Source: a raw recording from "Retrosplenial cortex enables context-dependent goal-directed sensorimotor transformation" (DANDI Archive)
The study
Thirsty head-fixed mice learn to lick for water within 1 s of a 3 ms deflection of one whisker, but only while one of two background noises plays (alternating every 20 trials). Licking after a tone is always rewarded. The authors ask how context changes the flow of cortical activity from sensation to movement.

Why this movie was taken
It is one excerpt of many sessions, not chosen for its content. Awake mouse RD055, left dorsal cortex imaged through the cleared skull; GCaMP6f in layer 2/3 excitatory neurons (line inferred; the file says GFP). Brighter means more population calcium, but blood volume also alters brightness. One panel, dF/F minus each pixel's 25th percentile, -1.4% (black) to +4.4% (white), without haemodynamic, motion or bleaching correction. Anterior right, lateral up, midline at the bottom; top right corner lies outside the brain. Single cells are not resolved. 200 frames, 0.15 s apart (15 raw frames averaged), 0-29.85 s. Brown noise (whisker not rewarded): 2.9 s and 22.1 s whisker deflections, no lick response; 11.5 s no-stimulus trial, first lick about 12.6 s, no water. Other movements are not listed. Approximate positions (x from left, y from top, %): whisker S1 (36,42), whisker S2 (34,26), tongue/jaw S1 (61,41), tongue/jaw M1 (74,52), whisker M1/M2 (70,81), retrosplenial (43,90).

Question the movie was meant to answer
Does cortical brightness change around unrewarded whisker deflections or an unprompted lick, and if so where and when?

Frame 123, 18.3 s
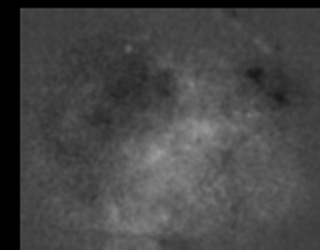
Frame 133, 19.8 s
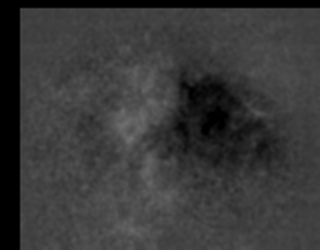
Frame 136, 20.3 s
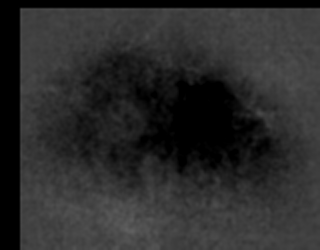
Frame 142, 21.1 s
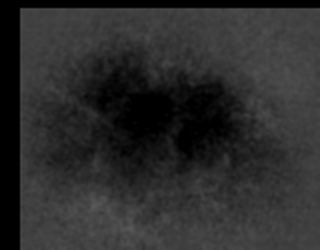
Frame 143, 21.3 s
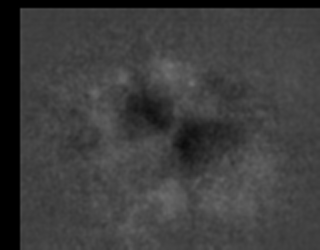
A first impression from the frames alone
A deep regional signal loss moves from front to back after a surge, then ends mostly in one sample. Seen: after the band peaks at 18.8 s, signal falls first in forelimb and tongue/jaw S1 (19.5-19.8 s). The loss engulfs whisker S1 by 20.4 s, with no distinct branching vessels, and largely lifts between 21.1 and 21.3 s (+1.3% at whisker S1, +1.6% at tongue/jaw S1 per notes), leaving two cores. Outer cortex and posterior medial cortex are little changed. Known: blood-volume signals usually change over about a second, and GFP dips in the notes cleared more slowly. Inference: part of the loss could be a silence of over one second across body-map regions after movement, ended by a shared restart. That would be long for an awake pause. A mix of delayed blood filling and a new burst on top of it remains possible.

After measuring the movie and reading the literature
Second-long dark patch ends in one sample
Once in one awake mouse, brightness over the touch areas of the cortex fell in steps from front to back for about a second and then mostly returned within 0.15 s, but control mice without a calcium sensor show equally long and deep dips, so silence of neurons is not shown.

No test that could prove neuronal silence can be run on this movie: there is no reflectance or isosbestic channel, no spiking, no video and no 100 Hz data. What follows rests on 1 event in 1 mouse, against 5 other movies.

Seen. After an activity surge, fluorescence drops over lateral body-map cortex for 1.20 s. Tongue/jaw S1 is dark by 19.80 s and whisker S1 from 20.10 s, while retrosplenial and auditory areas do not follow. Onset runs from front to back (rho -0.77), perhaps in a few steps. In one sample at 21.30 s, 83% of the core leaves the dark; none of 5 other movies reaches this (nearest 54%, in a GFP mouse, which reaches 97% over two samples). One frame later tongue/jaw S1 and anterolateral cortex flash to about +2% and are near +0.4% by 21.60 s.

Against silence. Of 6 other long dips in the same core, 4 are in GFP controls, as deep as -1.4%. In GFP PB194 arterial darkening fades into a diffuse, nearly vessel-free patch; a weaker early arterial pattern appears here too. The front-to-back order occurs in 5 of 13 other dips, 2 of them GFP. Depth, duration, direction and late absence of vessels therefore do not separate calcium from blood.

Against a simple blood echo. The dip follows the order of earlier activity (rho 0.67) and partly its strength (r -0.53), yet whisker S1 was weakly active and went very dark, while retrosplenial was active and did not.

The return. Its absolute patchiness (0.190) exceeds all 62 GFP rises (maximum 0.108), but normalised to each movie's background the excess vanishes (2.0-fold against 2.1- and 1.7-fold), and its spatial CV (0.34) lies within GFP values. The better evidence for a calcium burst is the brief two-area flash, perhaps orofacial movement (inference). The core does not fall below -0.5 again until 24.60 s.

Processing. Subtracting a constant per pixel cannot create the time course, but it sets the zero, so 'below baseline' means below this excerpt's 25th percentile. The display floor hides the trough. Averaging 15 frames hides any latency under 0.15 s, so 'one sample' means up to about 0.3 s. Uncorrected fluorescence could produce the dip, and a 30 s excerpt gives no event rate.

Reading. Blood absorption plus less calcium, ended by a probable burst (about 60%). The nearest opened paper, PMC12119086, already shows large sensor-independent GFP changes; spike-supported orofacial suppression is in PMC8285666. The source paper reports averages, and no such event in the passages read. What is left as new is one uncorrected example with an unusually sharp return.

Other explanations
1) Mainly a neuronal pause of over 1 s ended by a shared restart: about 15%. For: 83% one-sample return unmatched in 5 other movies. Against: long, late-vessel-free dips occur in GFP and one clears 97% in two samples; arterial change relative to dip depth (0.20) lies within GFP (-0.10 to 0.40); fall patchiness (0.08-0.12) is the same as this movie's background (0.093).
2) Purely haemodynamic fall and return: about 20%. For: GFP matches depth, duration, gradient and nearly the one-sample rise of the core mean (0.93-0.94% against 0.99%); background-normalised patchiness does not differ. PB194 also has faster single-sample falls (-3.12% at tongue/jaw S1, but in all regions together). Against: the flash at 21.45 s is confined to two areas.
3) Motion, stray light or decoding: about 5%. For: edge jumps at 18.15 and 19.2 s; image registration was not run. Against: at 21.30 s the edge changes by +0.09 and the outside trace is flat while the core rises 0.99%.

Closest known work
Nearest: PMC12119086 (opened): GFP widefield and two-photon signals change strongly with behaviour, vary over cortex and are comparable in size to activity sensors. Same: sensor-independent changes. Differs: averages in V1 and ACC, no spreading dip.
PMC8285666 (opened): spike-supported transient suppression of orofacial sensorimotor cortex, in hit and correct-rejection trials; tdTomato control shows negative intrinsic signals in visual cortex about 1 s after the visual stimulus. Differs: task-locked and averaged.
PMC5648115 (opened): blood-corrected GCaMP6 with best match to HbO2 at about 0.6-1.5 s offset; anterior-to-posterior delta waves under anaesthesia crossing in about 160 ms. Differs: faster waves, anaesthesia.
Abstract only: PMC12632314 (induced ON/OFF periods in awake mice), PMC4686423 (local slow waves).
Left as new: only one uncorrected example of a dip with an 83% one-sample return.

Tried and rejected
Arterial contrast relative to dip depth: main 0.20, GFP -0.10 to 0.40, other GCaMP dips -0.01 to 0.22; does not discriminate. Vessel template r falling from 0.17 (19.80 s) to -0.31 (21.90 s) might suggest constriction, but it was already -0.18 before the surge, so it may only be a return to the prior state. Fall patchiness as calcium evidence: dropped, equal to the movie's background. Patchiness of the return: kept only as an absolute value, because normalising to background removes the difference. Fall speed: GFP PB194 falls 1.39% in one sample at 4.00 s. Dip-map similarity: r 0.25-0.61 to GFP, 0.31-0.72 to other-movie GCaMP dips, not decisive. Automatic core per event gave near-complete one-frame returns in GFP too (e.g. 0.98 at 28.96 s in PB194, 1.03 at 13.05 s in PB193); these cores differ from the main core and may include stray light, which was not verified; a fixed mask was used instead. One search was refused at the limit.

